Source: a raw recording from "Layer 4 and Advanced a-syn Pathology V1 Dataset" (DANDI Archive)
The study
Alpha-synuclein preformed fibrils, which seed Lewy-like aggregates, were injected into mouse primary visual cortex (V1). Neuronal calcium was then imaged in vivo, in layer 4 at 3-6 months and in a separate Thy1-jRGECO1a line at an advanced stage of pathology.

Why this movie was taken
It is one of many runs (visual stimulation or spontaneous) collected to follow V1 activity after injection; it was not chosen for what it shows. It films a live Scnn1a-Cre:GCaMP8s mouse 3 months after injection; the file does not say whether it got fibrils or was a control. The run is labelled DG, read as drifting gratings; stimulus times are not stored. Two-photon GCaMP8s, mainly in layer 4 excitatory neurons, brightens when they fire and does not label aggregates. Left: fluorescence, fixed contrast. Right: same field, dF/F over each pixel's 30th percentile in this clip, 0% (black) to +93% (white); fine speckle is noise and embossed edges are tissue motion. Imaged at 10 Hz, 4 raw frames averaged per movie frame (0.4 s); 150 frames, 0-59.6 s, cut from raw frames 799-1398 of 1500. Rigidly aligned and smoothed; bleaching uncorrected. Spatial scale not recorded; orientation may be rotated or mirrored.

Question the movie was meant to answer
Which cells in the field change in fluorescence during the visual stimulation run, when, and how are those changes distributed in space and time?

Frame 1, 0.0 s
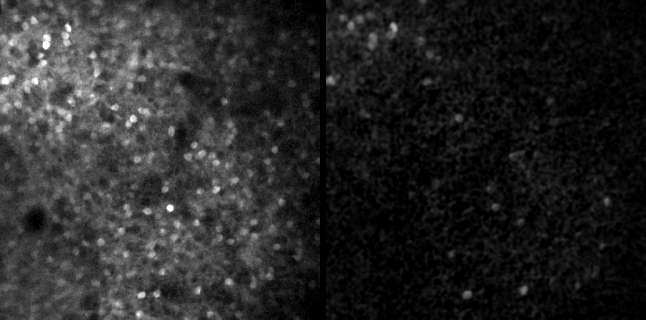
The field holds layer 4 excitatory neurons in V1 of a live mouse, small, densely packed cell bodies embedded in a haze of GCaMP8s-filled dendrites and axons. From other work, layer 4 is a main target of visual thalamus: thalamic input, amplified by recurrent excitation between neighbours and curbed by inhibition, makes these cells spike. Spikes open voltage-gated calcium channels, and the calcium binds GCaMP8s, which brightens quickly and fades more slowly as calcium is cleared. The run probes which cells respond, probably to gratings, in cortex where seeded alpha-synuclein might disturb synapses and excitability; whether this mouse received fibrils is unknown.

Right now activity is sparse. Most neurons sit near their own baseline, while a loose group in one corner of the labelled tissue and a few isolated cells elsewhere are modestly raised, consistent with recent firing. Resting brightness is a poor guide to this: many bright somata show little dF/F, so their brightness probably reflects expression, focus or steady calcium. The round dark gaps are probably blood vessels, and the dim flank may have weaker labelling or poorer optical access. The neuropil shows no broad rise, so no field-wide volley is evident, but one frame cannot separate evoked from spontaneous firing.

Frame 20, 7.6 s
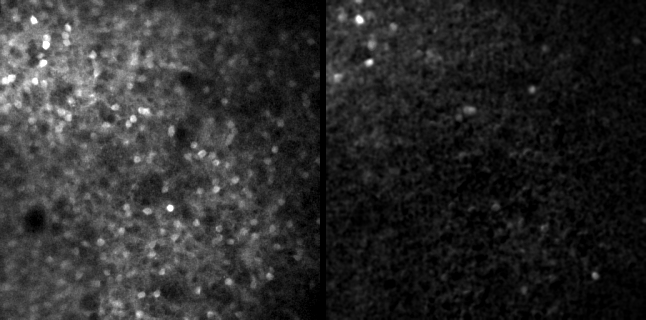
Layer 4 activity passes among scattered neurons rather than recruiting the whole population. The isolated pair of cells far from the corner group, raised at the start, soon falls back. A mid-field neuron then brightens by 2.4 s, peaks near 3.2 s at about 90% dF/F and has largely faded by 7.6 s, when its close neighbours are raised instead. In the corner group, one neuron is strong from 2.8 s and a second from 5.2 s, and both are still strong at 7.6 s. GCaMP8s loses half its signal in about 0.2 s in mouse brain [PMC10060165], so these cells probably keep spiking rather than firing one brief burst.

Neighbours peaking at different times fits mouse V1, where tuning is mixed and only weakly clustered [PMC4974656], and gratings could produce this handover. Without stimulus times, spontaneous firing fits equally well. One far-flank neuron is raised at 2.4 s and again at 6.8-7.6 s, too few episodes to call a rhythm.

The whole background swings by about 10-20%, with peaks near 3.2, 5.2 and 7.6 s and no measurable tissue shift. Resting cell bodies keep nearly the same excess over their surroundings, whereas a change in illumination would scale it. Shared calcium in dendrites and axons is therefore the likelier cause, though light from outside the focal plane contributes.

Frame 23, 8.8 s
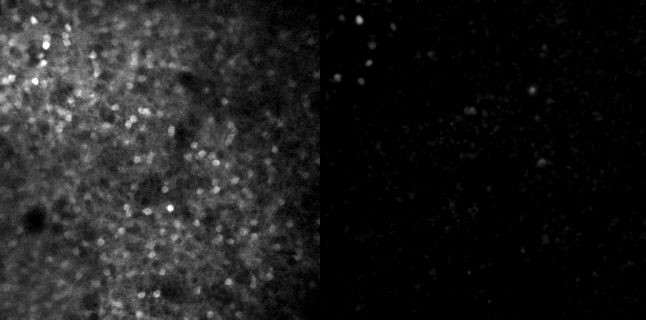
Layer 4 firing stays sparse and keeps changing members. In the corner group, one neuron that was barely raised at 7.6 s brightens at 8.0-8.4 s and is still visible at 8.8 s, and a neighbour peaks near 8.0 s. One of the two sustained neurons weakens, while the other remains the strongest. A mid-field neuron also emerges faintly by 8.8 s. That soma gains while the whole field is dimming, which makes its rise convincing; the same dimming exaggerates the apparent decay of other cells, including the mid-field neighbours raised earlier.

The far-flank neuron is already fading at 8.0 s, before most of the dimming, and has gone by 8.4 s. That suggests its spiking stopped and calcium was cleared, whereas another flank neuron stays raised throughout, probably still firing.

The shared drop, within about a second, leaves the tissue in place and the contrast of resting cell bodies almost unchanged. A fall in neuropil calcium therefore fits better than lost illumination or focus, though light from other depths is included. Staggered onsets could reflect different visual tuning or spontaneous firing; they say nothing about synuclein pathology.

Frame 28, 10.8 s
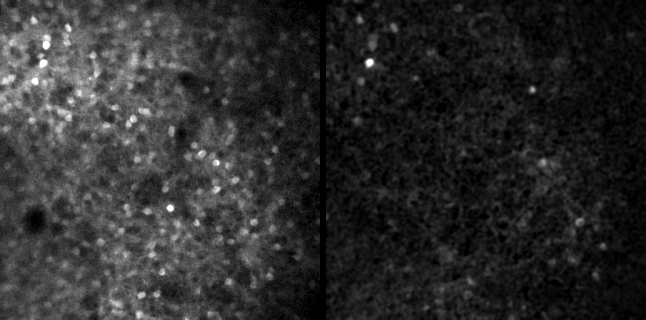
Layer 4 firing returns to a corner neuron that had been winding down. One of the two neurons that were sustained earlier, now modest at 9.2 s, climbs through 9.6 and 10.0 s to become the strongest in the field by 10.4-10.8 s. Its rise begins while the background is still low, so it probably reflects renewed spiking and calcium entry. The neuron that led the group at 8.8 s weakens through 10.4 s, so its firing has probably slowed. The mid-field neighbours also lose their signal by 10.8 s.

Several cells toward the far flank emerge at 10.4-10.8 s, including one well-defined soma. Some are probably firing, but the whole field rises with them, so weaker ones may only be unmasked. The isolated flank neuron dips to about 15% dF/F at 10.0 s and rebounds to nearly 50% by 10.8 s, far more than its surroundings, so fresh spiking is likely.

By 10.8 s the mesh of neuropil is raised almost everywhere, again without measurable tissue shift and with resting cell bodies as distinct from it as before. Shared dendritic and axonal calcium is the likelier source, because a change in illumination would have scaled that difference and defocus would have reduced it.

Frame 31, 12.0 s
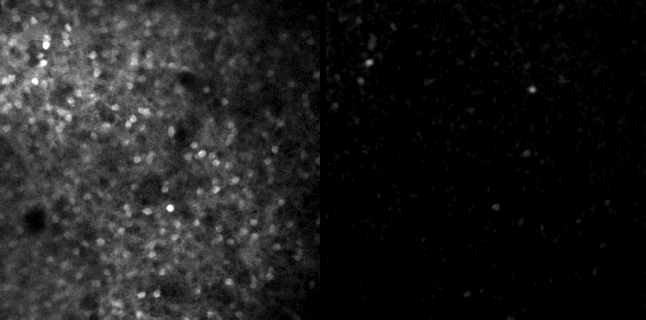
Layer 4 firing thins out, with a few neurons taking over as others go quiet. The leading corner neuron is still strong at 11.2 s, then fades through 11.6 and 12.0 s, probably as its spiking slows and calcium is cleared. An isolated neuron toward the far flank holds its signal through most of the background fall, so it is probably still firing.

At 11.2 s the brightest mid-field soma and a cell toward the field's edge rise. The latter soon decays, while the mid-field soma persists weakly at 12.0 s. Another mid-field neuron builds until 11.6 s as its immediate neighbour subsides, again showing that adjacent cells are active at different times.

A flank soma that emerged at 10.8 s loses about half its signal with each 0.4 s step, through 11.2 and 11.6 s. With no measurable tissue shift, that steady decay fits a short burst followed by calcium clearance. The near-uniform dimming by 12.0 s leaves resting cell bodies about as distinct as before, so it probably reflects falling calcium in shared dendrites and axons more than focus or illumination.

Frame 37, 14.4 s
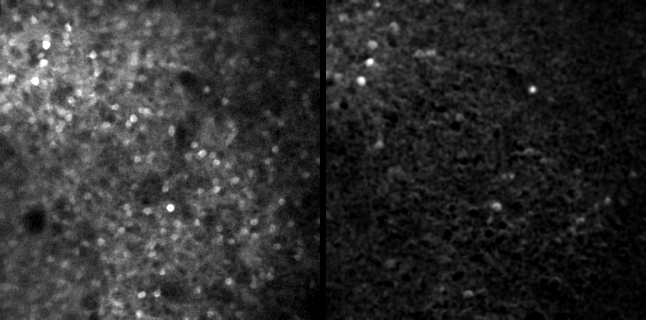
Layer 4 firing narrows to a few persistent neurons, then a wider set emerges as the background recovers. In the corner group, the neuron already raised at 12.0 s keeps its signal, while its close neighbour strengthens between 12.0 and 13.2 s. That neighbour gains while the field is still dim, so calcium entry is probably outpacing clearance as it spikes. Both are strong by 14.4 s, though the shared brightening inflates their last increase.

The isolated flank neuron weakens to 13.2 s, then rebounds sharply at 13.6 s. Its jump far exceeds the modest background rise, suggesting a fresh burst of spikes. A small far-flank soma rises at 13.6 s and fades by 14.4 s against the rising background, so unmasking alone cannot explain it.

The brightest mid-field soma disappears at 12.4 s and returns by 14.4 s, so its gap could be masking. The neuropil rises about 10% by 14.4 s. Its embossed texture shows slight tissue motion, but resting cell bodies keep their contrast, so shared dendritic and axonal calcium probably adds to this rise.

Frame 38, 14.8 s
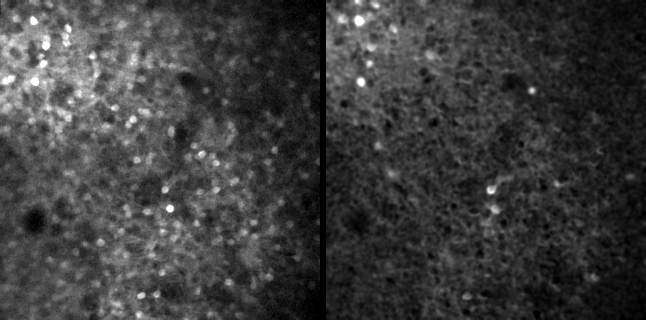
Layer 4 firing re-engages one corner neuron and recruits a mid-field one within a single 0.4 s step. At the outer edge of the corner group, the neuron that led at 6-9 s and had nearly subsided by 14.4 s becomes one of the strongest in the field, so it probably fired a burst that opened calcium channels faster than calcium could be cleared. A mid-field neuron also brightens, with a ring-like soma and a short attached process. The ring fits GCaMP8s excluded from the nucleus; the process is probably a dendrite carrying calcium, though a small tissue shift could have helped reveal it.

The longer-lasting corner neuron stays strong, but its close neighbour and the isolated flank neuron lose ground against a rising background, suggesting slower spiking.

The neuropil rises about 20% across the field and slightly more around the corner group. Resting cell bodies keep their usual excess over it, which favours calcium in shared dendrites and axons over brighter illumination or defocus. The same haze is a smaller fraction of a bright cell body, so some somata look dark within it without being inhibited. Broad rises near 3.2, 7.6, 10.8 and now 14.8 s are roughly 4 s apart, which could follow repeated stimuli, though one at 5.2 s does not fit.

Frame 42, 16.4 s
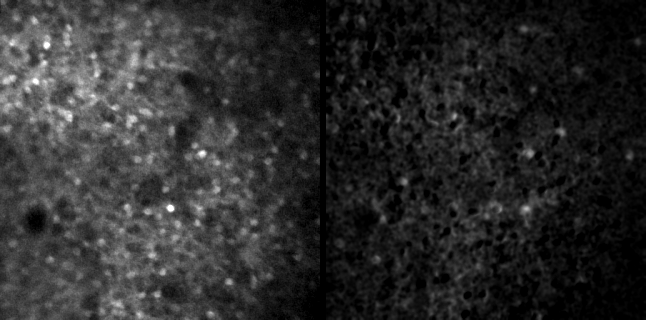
Layer 4 firing in the corner group winds down as tissue movement makes individual cells hard to follow. The neuron at the group's outer edge that surged at 14.8 s is still strong at 15.2 s, weaker at 15.6 s and close to its surroundings by 16.4 s, fitting a burst followed by calcium clearance. The longer-lasting corner neuron declines over the same second. The ring-like mid-field neuron and its process also fade quickly, but a slight focus change could contribute.

By 15.6-16.0 s the tissue is clearly moving: at 16.0 s resting cell bodies lose about a fifth of their contrast. Many somata become dark pits with bright rims, and at 16.4 s the pits persist without most of the embossing. The cells have probably shifted in depth as well as sideways, perhaps because the mouse moved, so the pits are not evidence of inhibition. The brightest mid-field soma and another mid-field neuron stay raised, making them the best candidates for continued firing. The corner's stronger neuropil rise has also gone, but motion prevents a clear reading of shared synaptic activity.

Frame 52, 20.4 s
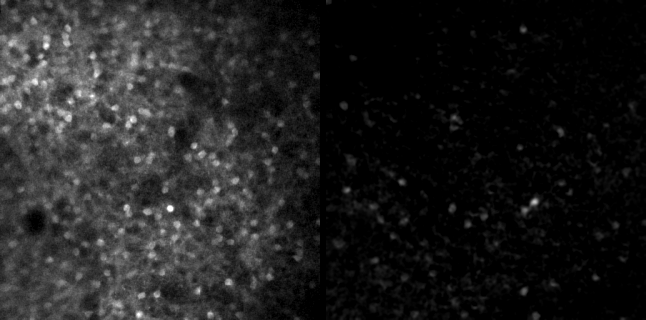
Layer 4 firing moves out of the corner group. A mid-field neuron begins a strong, sustained response between 16.4 and 16.8 s, right beside a cell that was already modestly raised. It stays near the top of the range through 18.8 s, then fades, though it is still the strongest at 20.4 s. Repeated spiking probably holds its calcium up before firing slows and clearance takes over. Its dimmer neighbour persists too; shared input or coupling is possible, but some of that signal could be optical spill.

Firing is staggered elsewhere: a distant neuron is strong at 16.8-17.6 s and then wanes, while a far-flank neuron peaks at 18.8 s and is weak by 20.4 s. Around 18.4-19.2 s about ten neurons outside the corner stand out together, yet almost none within it. The corner cells seem to have stopped firing, and their resting shapes are again recognisable as the tissue settles, so loss of focus is an incomplete explanation.

The neuropil falls sharply after 18.8 s across the field, so dimming exaggerates the late decays. Motion blurs the cells at 18.0 s; until then the bright mid-field soma shows mainly an off-centre rim, and its firing cannot be judged.

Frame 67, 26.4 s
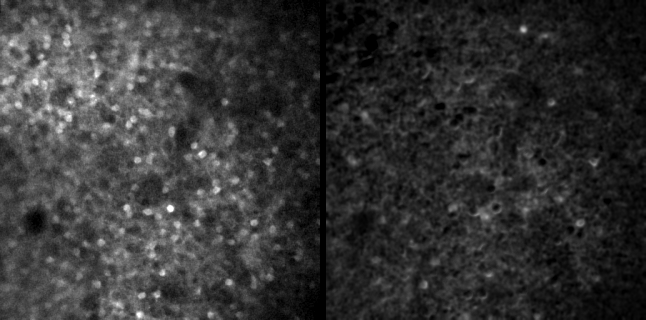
Layer 4 firing again passes between small sets of neurons, while the corner group stays quiet. A mid-field neuron brightens between 21.6 and 22.4 s and stays raised through 25.6 s. It remains clear at 24.4 s when the background is dark, so repeated spiking probably sustains its calcium. The strong responder from 20.4 s weakens, rebounds at 23.2 s, then largely fades by 25.6 s; a fresh burst is likely, though the background also rose.

The clearest new event is in two nearby neurons at the edge of the densely labelled tissue. Both rise at 23.6 s, peak at 24.0-24.4 s as the field dims and are much weaker by 25.6 s. Shared drive may have boosted both, but a single coincidence cannot establish coupling.

A far-flank neuron strengthens by 26.4 s. The widespread neuropil rise then, about 14%, leaves most resting cell bodies with their usual contrast, so shared dendritic and axonal calcium probably contributes. Dark pits with bright rims, including the brightest mid-field soma, show some tissue displacement and are not evidence of silencing. The corner cells still hold their resting shapes, so their quiet is probably reduced firing rather than loss from focus.

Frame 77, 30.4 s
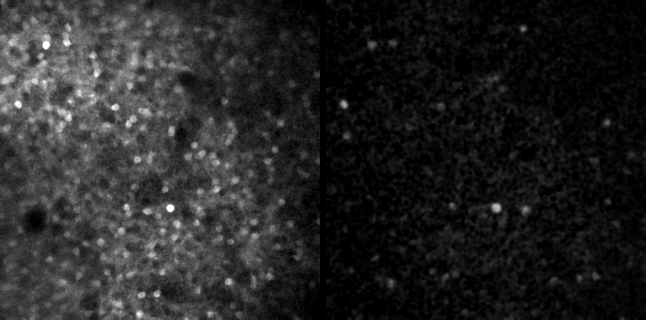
Three layer 4 neurons become strongly active almost together: two neighbours at the outer edge of the densely labelled tissue, one of them a member of the pair active at 24 s, and one on the distant flank. That returning neighbour and the flank cell rise at 27.6-28.0 s; the other neighbour joins by 28.4 s and peaks at 28.8 s. All three far exceed the brightened background, then decline over about 2 s, with the first neighbour still clear at 30.4 s. This fits a burst of spikes followed by slowing firing and calcium clearance, though the shared dimming exaggerates the fall. Such widely separated cells could share a preference for the same grating, but spontaneous coincidence remains possible. Two neurons farther from the corner also rise at 28.8 s.

As the embossing fades, the brightest mid-field soma changes from a rimmed pit to a compact signal by 29.2 s and stays strong at 30.4 s. It is probably firing now, because it stays high while the background falls, although its return to focus confounds the onset. Two neurons in the dense tissue also emerge faintly at 30.0-30.4 s, continuing the turnover. The neuropil's fall to near baseline probably reflects reduced shared activity, since resting cell bodies stay as distinct as at the peak.

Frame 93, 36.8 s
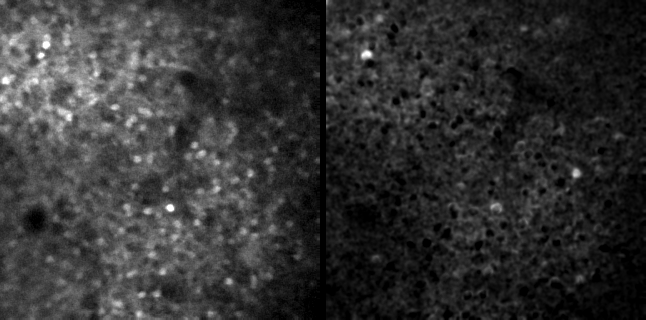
Layer 4 firing dwindles to almost nothing by 33.6 s, then two neurons become strongly active by 36.8 s. The brightest mid-field soma fades by 31.6 s and is lost by 32.8 s although the tissue stays sharp, so calcium clearance after its burst is likely. One of the two edge neighbours from the earlier burst declines more slowly, until 33.6 s, and its distant flank partner rises again at 31.6 s. A different isolated flank neuron, the one that strengthened at 26.4 s, is the clearest event of the lull: near baseline at 32.4 s, it is raised at 33.6 s against a nearly black background, peaks at 35.2 s and lasts to 35.6 s, so it probably fired repeatedly.

At 35.6 s the tissue moves sharply, smearing the somata. By 36.8 s one corner neuron and one distant flank neuron stand far above the neuropil and are bright in the fluorescence too, so both are probably spiking. The corner's return ends about 20 s in which its neurons were nearly silent while their resting shapes remained visible.

The neuropil is lowest at 33.2-33.6 s, when firing is sparsest. It is already rising by 35.2 s, before the strongest smear, so shared activity probably contributes. If the mouse moved, arousal could have raised both.

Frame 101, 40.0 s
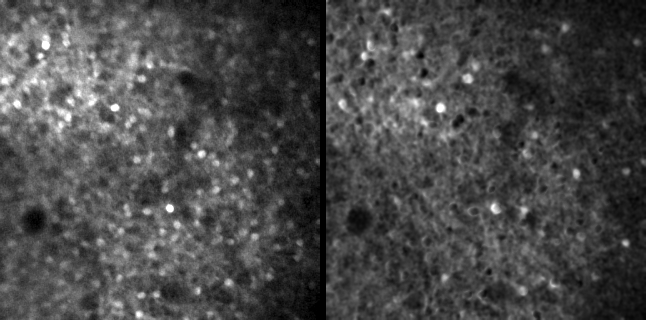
Layer 4 firing recovers from the lull as different neurons join in turn. The corner neuron that led at 36.8 s fades after 37.2 s, probably as spiking slows, and a touching neighbour emerges by 38.8 s; both are raised at 39.6 s. Farther into the tissue, a neuron modestly raised at 38.4 s becomes strong within 0.4 s and stays so through 40.0 s. It gains while the background falls and the tissue is steady, so calcium entry during a burst explains it better than focus. A distant neuron is strong from 38.4 s, peaks at 38.8 s and is weaker by 40.0 s. The brightest mid-field soma holds its signal throughout, so it is probably firing repeatedly.

At 40.0 s more corner and far-flank somata appear as neuropil rises by about 30%, and by nearly 40% around the corner group. Resting cell bodies keep their usual excess over the haze, which brighter illumination would have scaled up and defocus would have reduced. Shared dendritic and axonal calcium is therefore the best explanation. The haze is a smaller fraction of a bright cell body, so many dark pits here need no movement to explain them, though some texture shows slight displacement.

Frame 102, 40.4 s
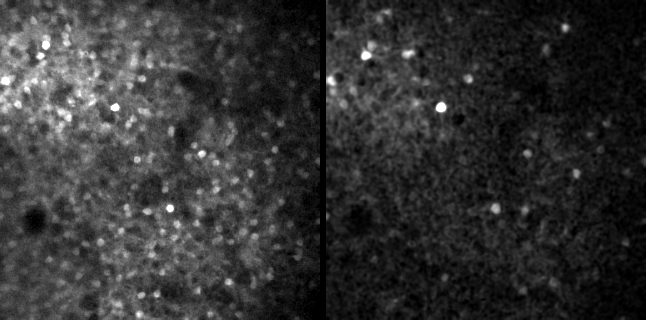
Several layer 4 neurons in the corner group probably fire harder just as the surrounding neuropil signal collapses. One corner neuron strengthens further, and two others nearby, one at the field's edge, stand out clearly for the first time in this episode. They gain against a falling background, so calcium entry during new spiking is likely. The strong neuron farther into the tissue stays near the top of the range, and the brightest mid-field soma keeps a compact signal, so both probably continue firing. Two far-flank neurons and another corner cell weaken, but the shared dimming exaggerates their decline.

The broad neuropil rise seen at 40.0 s halves within 0.4 s. GCaMP8s itself loses half its signal in about 0.2 s in mouse brain [PMC10060165], so so quick a fall is compatible with calcium clearing from dendrites and axons and does not require an optical cause. Resting cell bodies keep their contrast through it, which also argues against a focus or illumination change. The haze remains strongest around the corner group, where the active cells cluster, so local activity probably outlasts the wider rise there.

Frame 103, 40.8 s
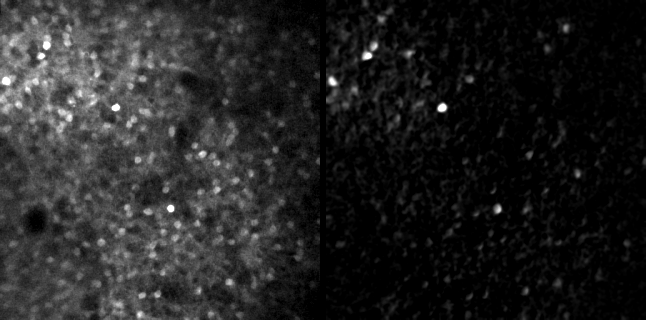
The active set narrows to a few layer 4 neurons whose calcium stays high as the signal around them drops towards baseline. The strong neuron farther into the tissue is still near the top of the range, and the leading corner neuron and the one at the field's edge also hold. In the corner, the leader's touching neighbour strengthens against the falling background, so calcium entry from new spiking probably outpaces clearance. Shared input could drive this adjacent pair, though optical spill might contribute.

Another corner neuron that stood out at 40.4 s is already much weaker, so its spiking has probably slowed. The brightest mid-field soma persists less strongly, and the far-flank cells weaken, but the shared dimming exaggerates both declines.

Neuropil is now close to baseline over most of the field but still about 7% up around the corner group, where the active cells are. That residue fits dendritic and axonal activity local to the ensemble. Resting cell bodies remain as distinct as before, so the fall from 40.0 s is better explained by calcium clearing from shared processes than by refocusing.

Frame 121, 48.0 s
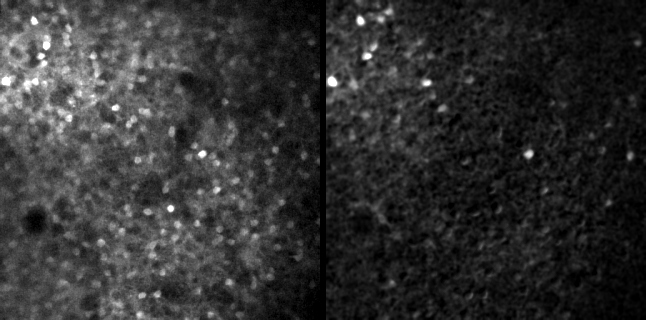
Layer 4 firing becomes concentrated in a persistent corner ensemble, while single neurons join and leave around it. In the touching pair, one member stays strong throughout, whereas its neighbour sinks to near the haze at 44.0 s and again at 44.8-45.6 s before recovering. Repeated spiking probably sustains both, but their separate dips argue for partly independent drive and against optical spill alone. A third neuron touching them strengthens by 46.4 s and weakens by 48.0 s. The edge neuron weakens by 42.0 s, then regains strength and is very strong at 48.0 s. Farther out in the corner, one neuron is strong by 42.0 s, a nearby cell joins by 44.4 s, and the second is the stronger at 48.0 s.

The neuron that dominated at 40.8 s fades by 43.2 s to a lasting weaker signal, fitting slower spiking. Between it and the corner group, another neuron is strong at 44.4 s, weak at 46.8 s and strong again at 48.0 s, suggesting two bursts. A mid-field neuron rises at 43.6 s, subsides near 45 s and is strong again from 46.0 s.

The brightest mid-field soma loses its dF/F signal but remains bright, showing high resting fluorescence. Neuropil rises and falls repeatedly, often most around the corner group, while resting cell bodies keep their contrast, so local dendritic and axonal activity is the likelier cause despite some motion texture.

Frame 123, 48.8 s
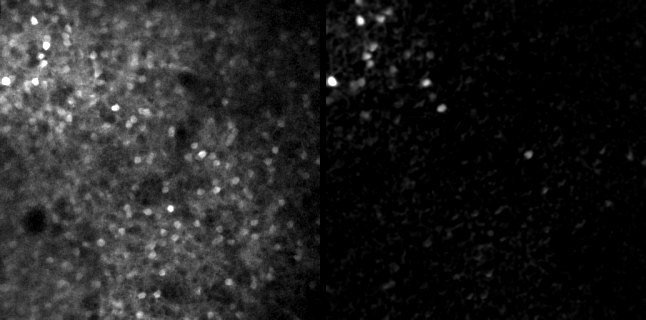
Layer 4 firing is increasingly confined to the corner ensemble and its nearest neighbours, as neurons elsewhere lose signal. The third neuron beside the touching pair, which had weakened by 48.0 s, strengthens again at 48.4 s and persists while the background drops, so new spiking is likely. The pair's stronger member has weakened by 48.8 s, so the three are not rising and falling as one unit. Another corner neuron brightens at 48.4 s and is much weaker 0.4 s later, at most a brief burst. The edge neuron stays near the top of the range, probably still firing.

The neuron that dominated at 40.8 s holds its signal against the fall, suggesting continued spiking, while the one between it and the corner wanes, ending its second burst. The mid-field neuron fades steeply, probably through calcium clearance, though dimming exaggerates this.

The broad neuropil rise has gone by 48.8 s, leaving a faint excess around the corner group. Resting cell bodies keep their contrast as it goes, so the fall probably reflects calcium clearing from shared dendrites and axons, with the remainder local to the active ensemble.

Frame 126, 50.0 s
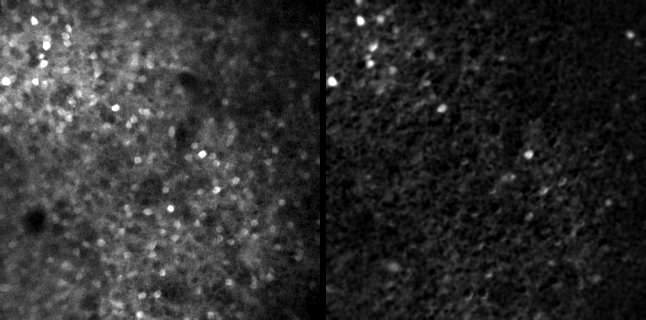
Layer 4 firing spreads beyond the corner ensemble again as a mid-field neuron and a far-flank neuron become strongly active. The mid-field neuron that was fading at 48.8 s weakens further by 49.2 s, then climbs through 49.6 s to a strong signal at 50.0 s. The flank soma emerges at 49.6 s and strengthens by 50.0 s, becoming visible in the fluorescence too. Both far outgain the surrounding haze, so new spiking and calcium entry are likely. Their shared timing could reflect a common stimulus or chance.

In the corner, the edge neuron stays strong. Within the adjacent trio, the middle member fades while the outer two persist, further evidence that neighbours fire separately. The neuron that dominated at 40.8 s dips, then recovers, while the one between it and the corner declines against the rising background, fitting slower spiking and calcium clearance.

The widespread neuropil rise from 49.6 s brings some motion texture and dark pits. Resting cell bodies nevertheless keep their usual excess over it, so added calcium signal from dendrites and axons is more likely than defocus or brighter illumination.

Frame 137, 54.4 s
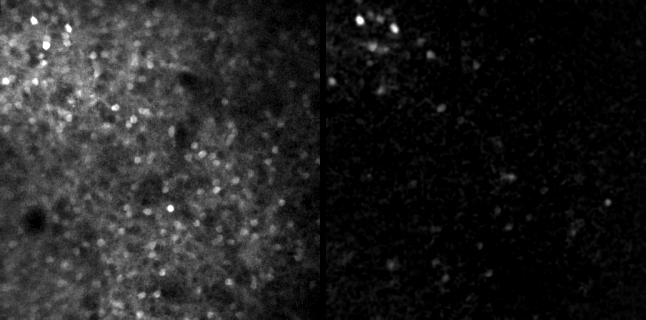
Layer 4 firing contracts back into the corner ensemble, where a new neuron joins a persistent one. The mid-field and far-flank neurons raised at 50.0 s fade early, while the neuropil is still elevated at 50.8 s, so they probably fired a brief burst. One outer-corner neuron stays near the top of the range throughout. Its neighbour is modest at 52.0 s but strong from 52.8 s to 54.4 s as the background darkens, so sustained spiking probably outpaces calcium clearance. The edge neuron holds until 52.4 s, then declines steadily. One outer member of the trio fades while the other persists.

The neuron that dominated at 40.8 s weakens, rebounds at 52.8 s against the falling background and wanes again, suggesting another short burst. At 53.6 s about eight neurons outside the corner stand out together, several at 40% dF/F or more in a haze of only about 3%, so they are probably firing rather than unmasked. Most are weaker by 54.4 s, fitting a brief, widely scattered volley. The brightest mid-field soma goes from a rim to a compact signal at 51.6 s and has faded by 52.8 s; refocusing confounds its onset.

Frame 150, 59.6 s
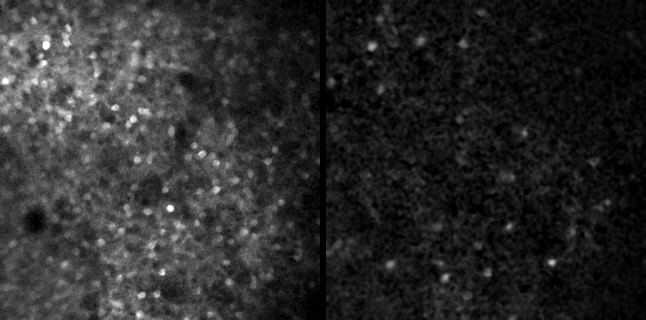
Layer 4 firing hands over once more as the outer-corner pair declines and new neurons join. The pair remains visible through the near-black background at 56.8 s but has almost gone by 58.8 s, fitting slowing spikes and calcium clearance. The remaining trio member dips by 57.2 s, strengthens again by 58.0 s and persists, while two more neurons in and near the corner emerge by 58.8-59.6 s.

Outside the corner, the far-flank neuron peaks at 54.8 s and fades. A mid-field neuron rises to about 45% dF/F at 56.0 s against a falling background and is faint by 56.8 s, probably a short burst. Another neuron appears at 58.8 s with thin linked processes, possibly calcium-filled dendrites; by 59.6 s its soma is strong and the processes have faded. Two or three other cells in the same region also stand well above the modest haze by 59.6 s and are probably firing, while the faintest may only be unmasked.

The movie ends with sparse, shifting activity still under way. Without stimulus times, it cannot separate each cell's grating tuning from spontaneous firing, nor reveal any effect of synuclein.

